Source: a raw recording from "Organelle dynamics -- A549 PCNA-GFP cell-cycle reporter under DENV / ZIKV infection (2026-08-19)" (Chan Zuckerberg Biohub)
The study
Live A549 human lung adenocarcinoma cells, endogenously tagged with PCNA-GFP, were left uninfected or infected with Dengue or Zika virus at MOI 5 and imaged in 3D every 30 minutes on a correlative label-free and light-sheet microscope (mantis). Seeding was 70,000 cells per well; 25 fields were filmed per condition.

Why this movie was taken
It is one field of the uninfected control, well B2, for comparison with the Dengue (B3) and Zika (B4) wells. Left panel: PCNA-GFP fluorescence (white), a reporter of DNA replication foci in S phase. Right panel: label-free phase of the same field, one plane. 67 frames, 30 min apart, from 5 h to 38 h after the other wells were infected; 0.227 µm per pixel. Fluorescence is a projection that may not span the whole cell depth, reduced in size, shown at gamma 0.55 with fixed contrast; the brightest parts can saturate. Bleaching, drift and focus are uncorrected. Fields of one well can overlap, so they are not independent replicates. The field was not chosen for what it shows and may be uneventful.

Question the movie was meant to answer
Without virus, how do the PCNA signal, the nuclei and the cells' appearance behave over these 33 hours?

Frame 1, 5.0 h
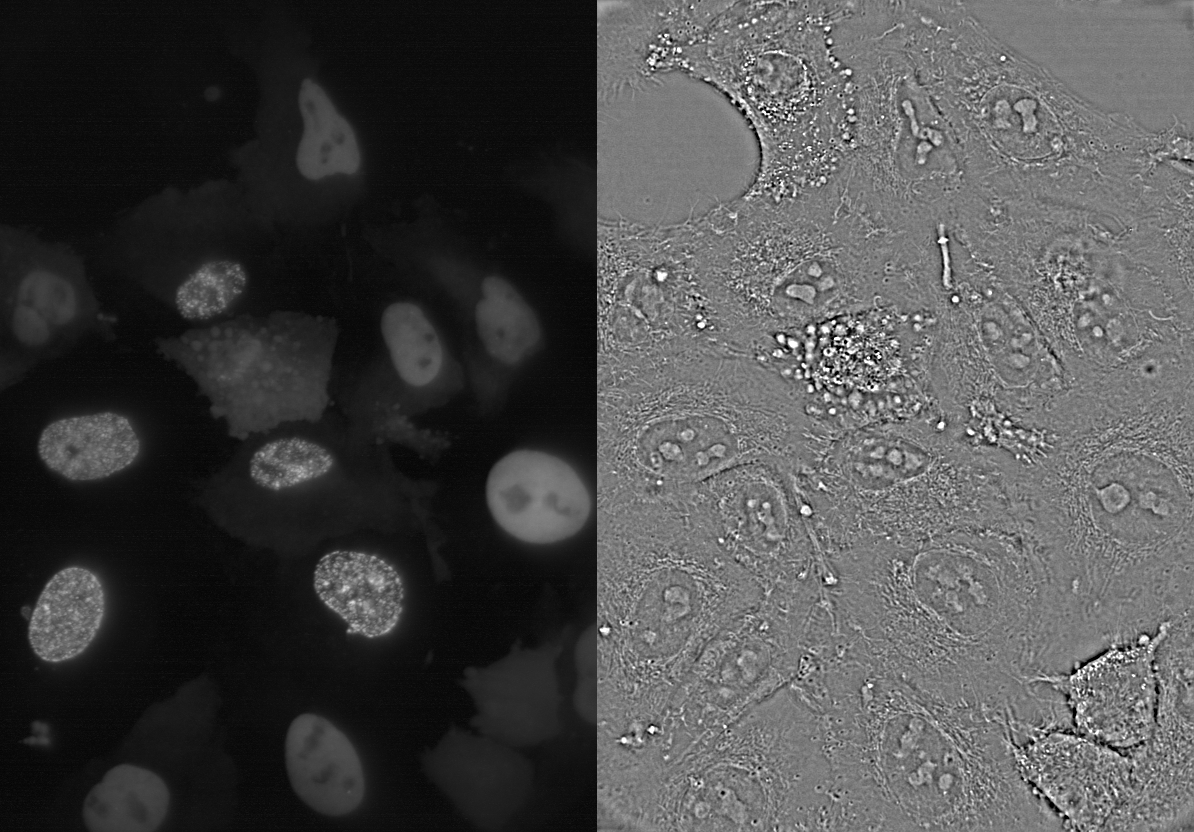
These A549 cells make PCNA-GFP from the endogenous gene, so the signal follows the sliding clamp that tethers DNA polymerases to replicating DNA. In other live-cell work, PCNA is diffuse in the nucleus in G1 and G2, gathers into many fine foci in early S, then into perinucleolar and peripheral foci in mid S, and finally into fewer, larger foci as heterochromatin replicates. It disperses through the cell when the nuclear envelope breaks down in mitosis. This uninfected field asks how that cycle runs without virus.

The population is unsynchronised. Five nuclei carry foci and are replicating DNA: the two at the left have fine, dense puncta, suggesting earlier S phase, while the indented nucleus has coarser foci and a marked rim, probably mid S. Other nuclei are smooth except for holes where nucleoli exclude PCNA. The large, bright one is plausibly G2, but a single frame cannot separate G1 from G2 with certainty.

Most cells are well spread, with prominent nucleoli and fine cytoplasmic texture in phase, and they leave some substrate bare. Two adjoining compact cells of similar size show dim, cell-wide GFP without a distinct nucleus; this fits sisters just out of mitosis, before PCNA is back in a nucleus. A central cell packed with vesicles also holds PCNA cell-wide. It may be stressed or in or after an abnormal mitosis, and one frame cannot say which.

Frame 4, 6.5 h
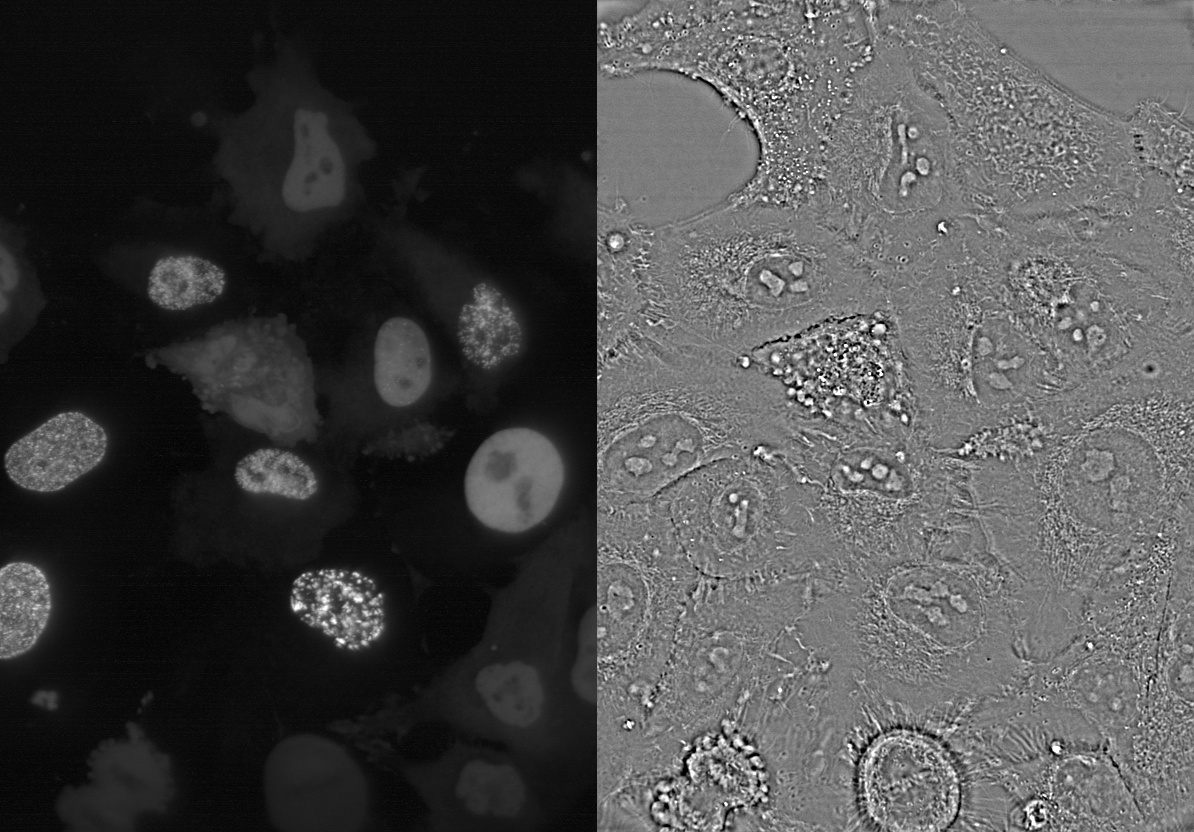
The cycle is running at several stages at once. The two compact cells near the bottom right corner spread, PCNA marks faint nuclei in both by 5.5 h, and these are clear by 6.0 h. They are probably sister cells leaving mitosis, with rebuilt envelopes importing the protein into early G1.

Toward the right, a smooth nucleus turns grainy at 5.5 h and has clear foci by 6.0 h, as clamps load at replication sites: it has entered S phase. The indented nucleus moves the other way along the program, its foci becoming fewer, larger and brighter, consistent with mid to late S.

A cell at the bottom edge, still with a smooth nucleus at 6.0 h, is round and anchored by retraction fibres at 6.5 h, its PCNA diluted through the cell. Its envelope has probably broken down, which makes it G2 in hindsight. Its left neighbour, whose nucleus had already lost its nucleolar holes at 6.0 h, now holds PCNA cell-wide and is pinched into two blebbing lobes. That fits a cell dividing, from prophase to cytokinesis within about half an hour, though one frame does not exclude apoptosis.

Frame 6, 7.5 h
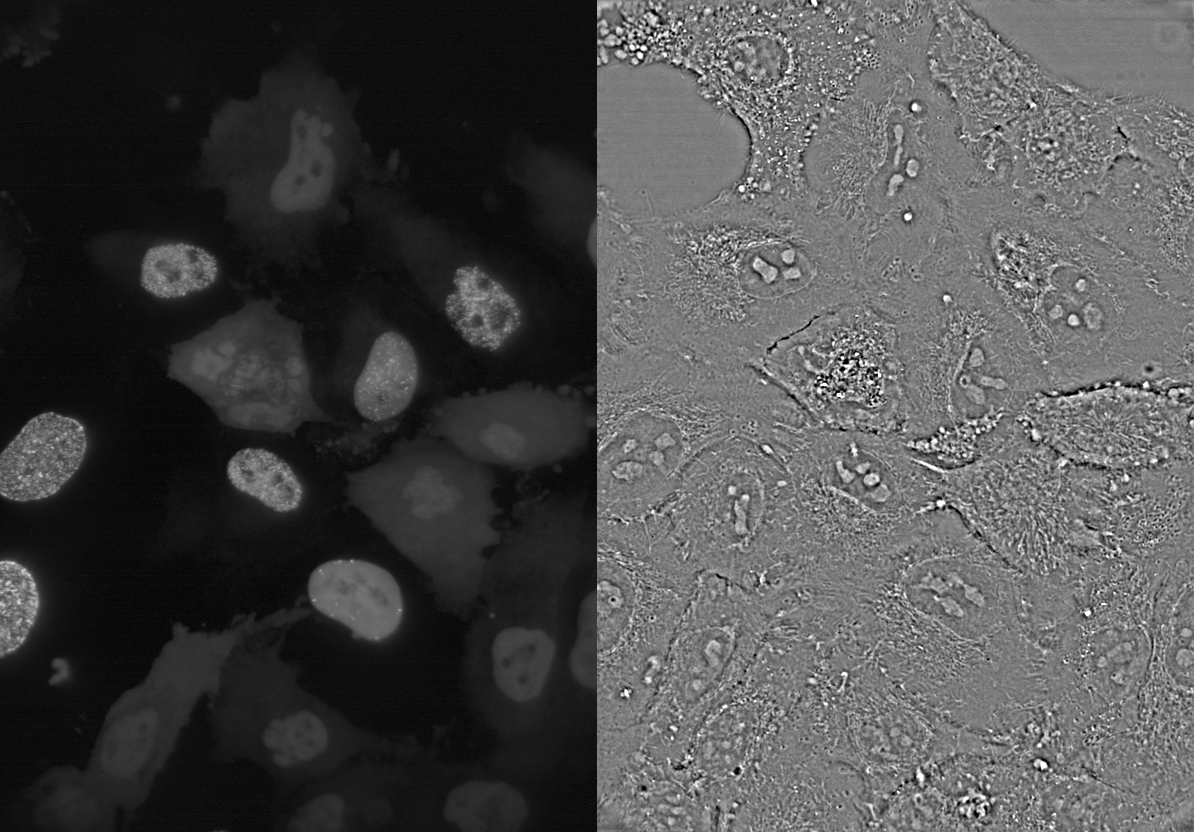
The large, bright nucleus has completed the step that proves it was in G2: by 7.0 h the cell is round and its PCNA fills the whole cell except a dark bar, probably the chromosome plate excluding it. By 7.5 h two spreading daughters are already concentrating PCNA in small, dim nuclei, so rounding, division and early nuclear import took about an hour or less. At the bottom, the blebbing cell resolves into two spread cells with nuclei, and its round neighbour has divided as well, so three tagged cells have left mitosis within an hour.

The indented nucleus finishes S phase: its foci dwindle to large rim clusters, then to a few peripheral dots as freed clamps fill the nucleoplasm, marking the approach to G2. Near the centre, a smooth nucleus gains scattered fine foci, entering S.

A cell beside the upper right gap rounds up in phase, then spreads again, apparently as two cells, with no detectable PCNA-GFP. Some cells are probably untagged, so fluorescence undercounts divisions. The vesicle-packed cell flattens and shows several PCNA-rich patches, possibly multiple nuclei.

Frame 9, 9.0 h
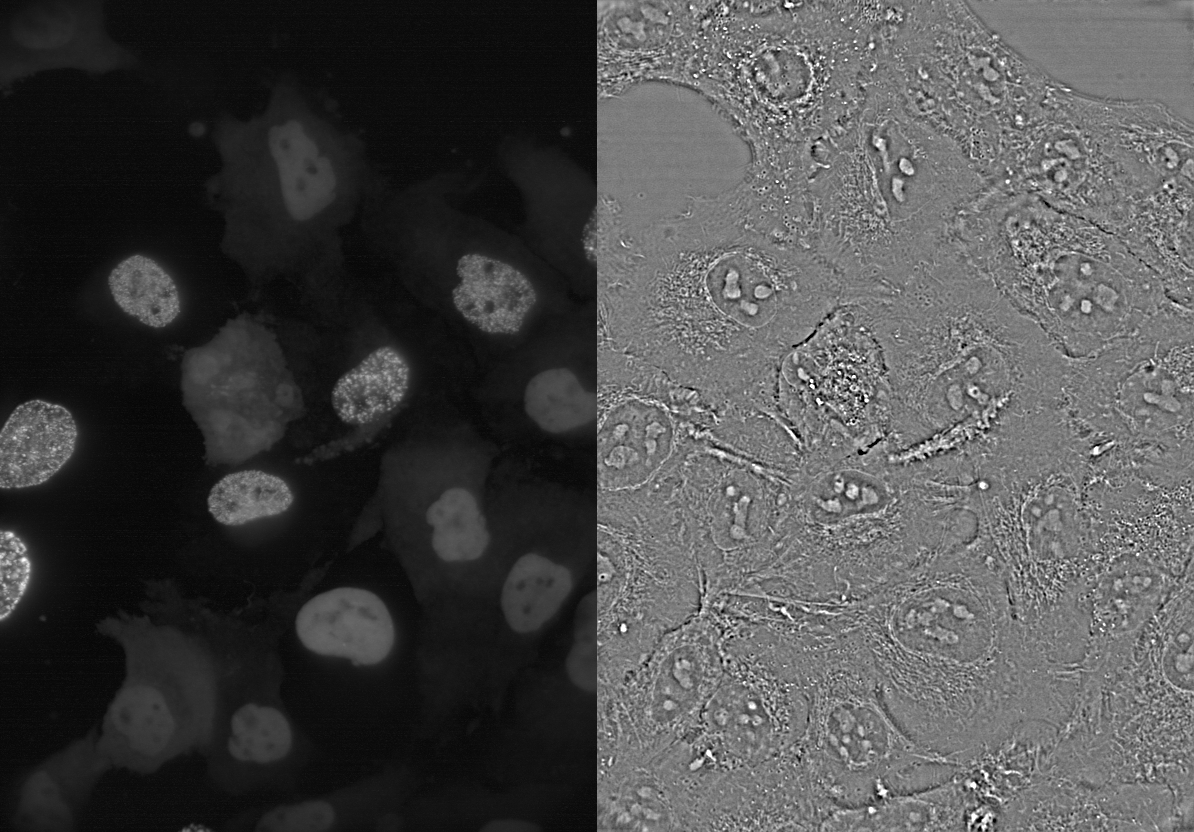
The indented nucleus has completed S phase. Its last few peripheral PCNA dots fade between 8.0 and 8.5 h, leaving a smooth nucleoplasm with nucleolar holes: the final clamps have been unloaded and the cell is in G2. The nucleus near the centre is at the opposite end of the program. Its sparse foci of 7.5 h become dense by 8.0 h and brighter and coarser by 9.0 h, so origin firing probably spread across its genome within about an hour. The two nuclei at the left develop a brighter rim, consistent with replication moving toward peripheral chromatin in mid S.

The new daughters are settling into G1. PCNA shifts from cytoplasm to nucleus as import proceeds, their nuclei enlarge, one still lobed, and nucleoli become visible in phase. The apparently untagged pair also regains clear nucleoli.

The vesicle-packed cell blebs at 8.5 h, then smooths by 9.0 h, still with cell-wide PCNA and several patches. It is abnormal, but death is not established.

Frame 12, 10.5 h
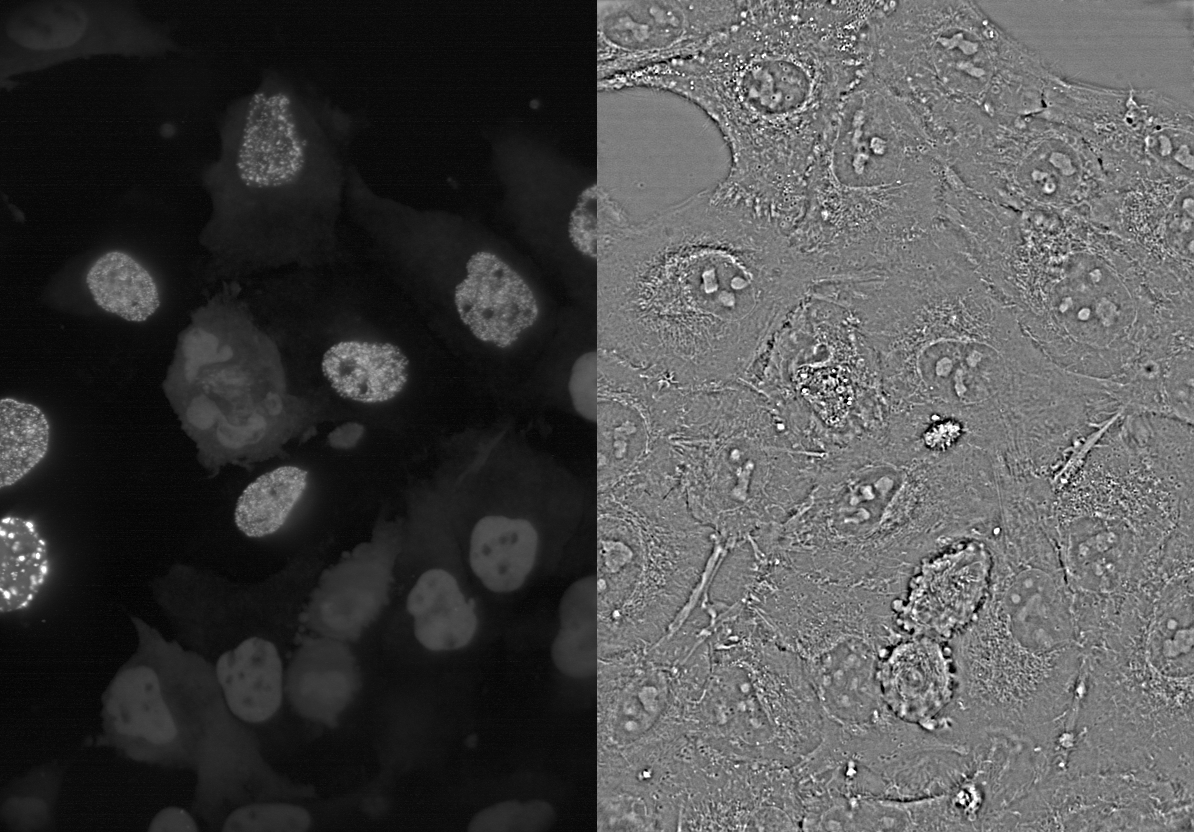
The indented nucleus that finished replicating has now gone through mitosis. At 9.5 h its PCNA holes and its phase nucleoli have largely vanished while the nuclear outline persists, as expected when nucleoli disassemble in prophase. By 10.0 h the cell is a sphere filled with PCNA, apart from a faint darker band that is probably the chromosome plate. By 10.5 h two blebbing daughters lie on either side of that band, with PCNA starting to concentrate centrally, presumably in reforming nuclei. Only 1 to 2 h separated its last visible foci from envelope breakdown, a short G2.

The uppermost tagged nucleus enters S phase: it is smooth at 9.5 h, faintly speckled at 10.0 h and full of foci by 10.5 h. The lower nucleus at the left edge resolves into few, large, bright clusters, marking late S.

The vesicle-packed cell now shows distinct, irregular PCNA-rich bodies, supporting multiple or fragmented nuclei. Nearby, a GFP-containing strip contracts into a compact body without a clear nucleus, possibly a cell fragment.

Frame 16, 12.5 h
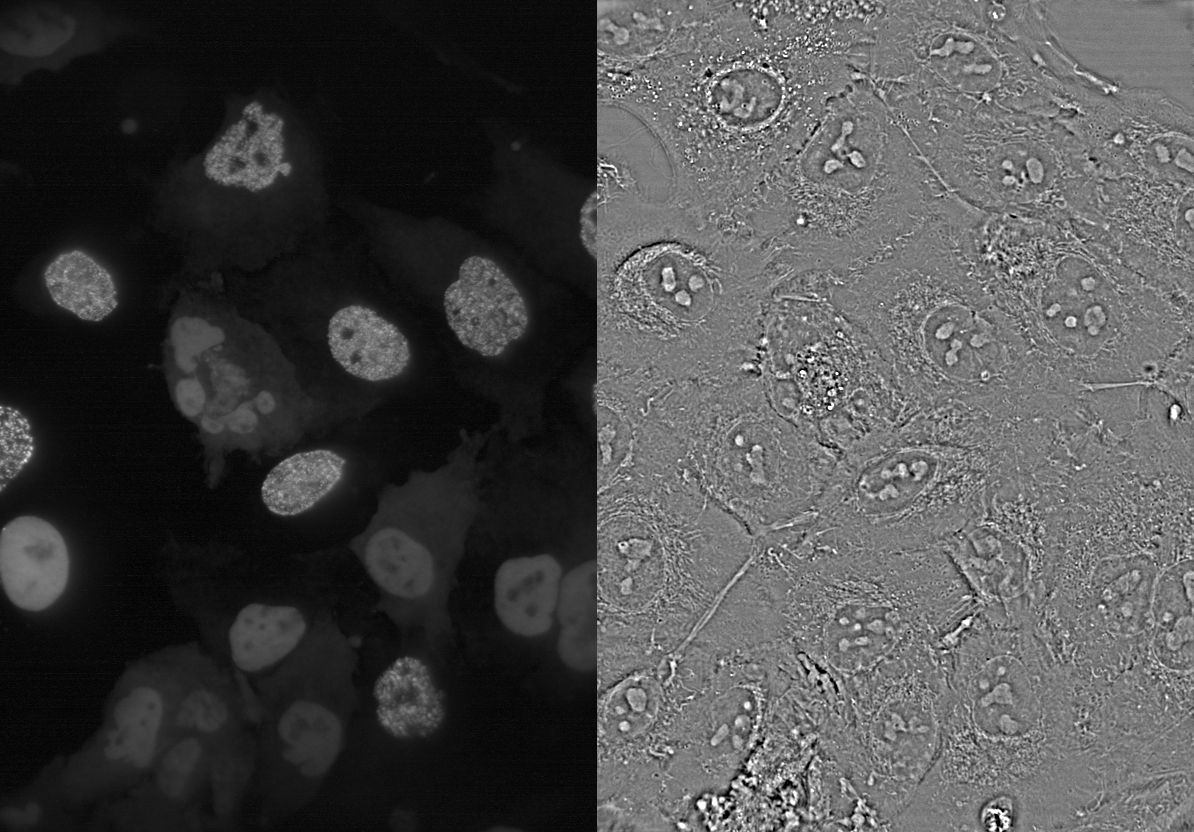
The lower nucleus at the left edge finishes replicating its genome and enters G2. Its large late-S clusters collapse to a few peripheral dots by 11.0 h and nearly all are gone by 12.0 h, as freed PCNA spreads evenly through the nucleoplasm. This repeats the endgame seen in the indented nucleus. Its upper neighbour's foci coarsen and brighten. The uppermost nucleus, only about 2 h into S, has dense fine foci that spare its nucleoli, and a small PCNA-positive bud appears on its edge by 12.0 h.

At lower centre-right, a nucleus still smooth at 11.5 h fills with foci by 12.0 h, entering S phase. It is a daughter of the cell that divided just after 7.0 h, so its G1 lasted only about 4.5 h. The two newest daughters spread and rebuild nuclei with nucleolar holes, consistent with G1. At the bottom, another cell is round at 11.5 h and blebbing at 12.0 h; two dim nuclei there by 12.5 h are probably its products.

The vesicle-packed cell stays attached, its PCNA-rich bodies now rounder and sharply bounded. They are probably import-competent nuclei or micronuclei, perhaps after a failed mitosis. The suspected cell fragment flattens and fades.

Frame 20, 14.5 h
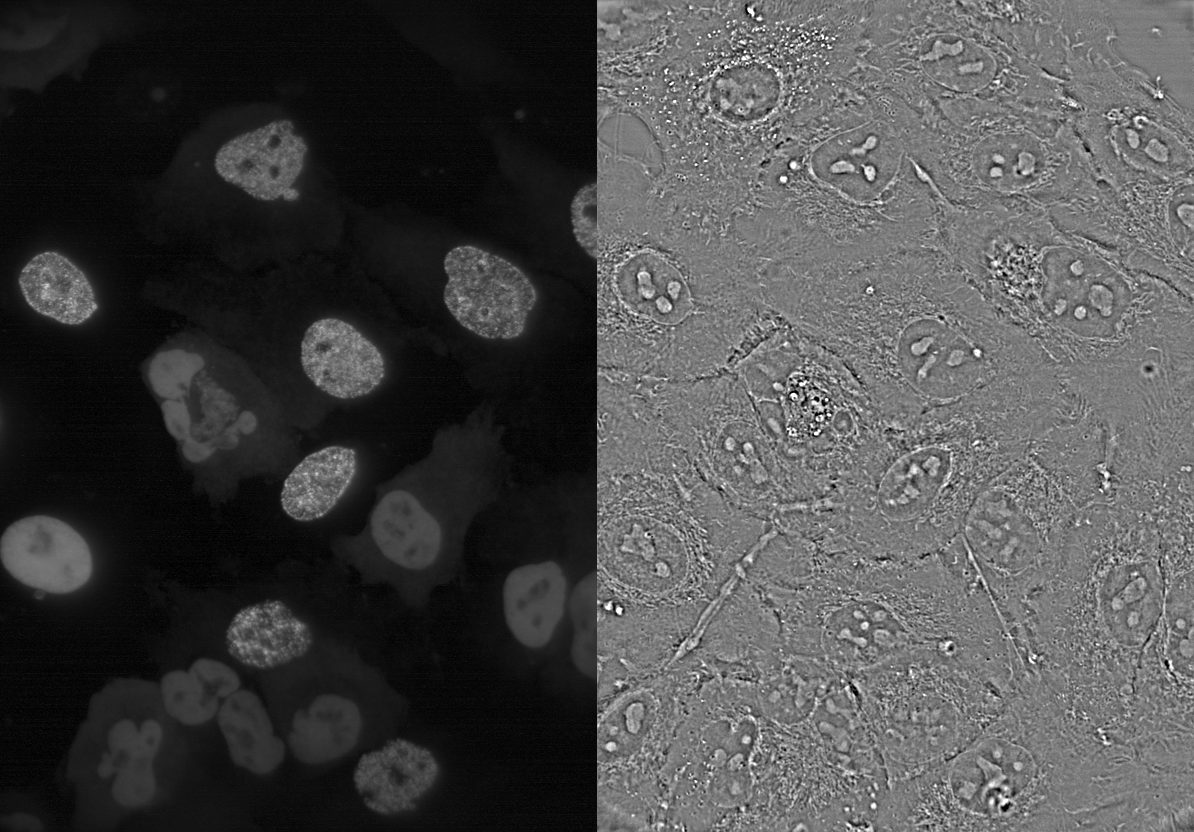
Another cell commits to replication: the lower-central nucleus is smooth through 13.5 h, faintly speckled at 14.0 h and filled with distinct foci by 14.5 h. The step from few foci to many again takes about half an hour, consistent with a rapid spread of clamp loading. The other replicating nuclei change more slowly. The upper right nucleus develops brighter clusters within its finer foci, probably moving deeper into mid S.

The nucleus that finished S phase at the left edge stays bright and smooth, with its nucleolar hole intact. Its G2 has lasted at least 2.5 h, longer than the indented cell's, so G2 length varies without infection.

At the bottom, the two newest daughters flatten, and their nuclei become sharper, brighter and lobed, consistent with continued import and settling into G1, although flattening also brings nuclei into focus. The vesicle-packed cell stays attached; its PCNA-rich bodies crowd together but show no clear replication foci.

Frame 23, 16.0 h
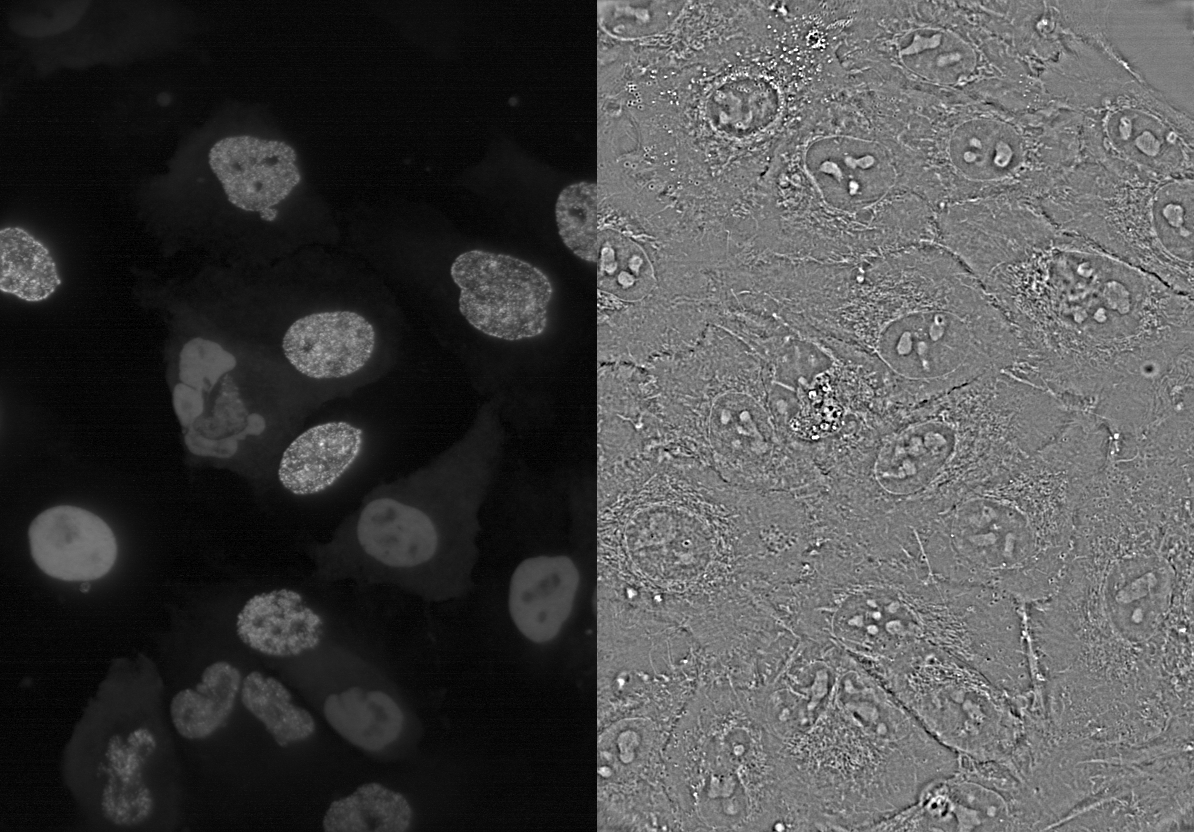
Three lobed nuclei at the bottom of the field enter S phase close together. The leftmost is smooth at 15.0 h, has bright, patchy PCNA clusters by 15.5 h and resolves into foci by 16.0 h, suggesting that clamps load in some regions before others; it was born near 7 h, so its G1 lasted about 8.5 h. The adjacent pair stays smooth through 15.5 h, then becomes granular in both nuclei by 16.0 h, about 4 h after the mitosis that formed them. These two nuclei share one organelle-rich zone with no visible border between them, so they may sit in one binucleate cell, where common S-phase activators would start both together; sister cells with similar G1 lengths remain possible. Their irregular shape does not prevent replication.

The G2 nucleus at the left edge may be approaching mitosis. It is still rounded and rich in diffuse PCNA, but its nucleolar hole is fading and its phase nucleoli have lost contrast, as in the indented cell's prophase; a focus change could contribute. Its G2 has now lasted about 4 h.

Its upper neighbour and the central oval nucleus gain brighter rims and internal clusters, consistent with mid S. The abnormal multinucleate cell persists without clear replication foci.

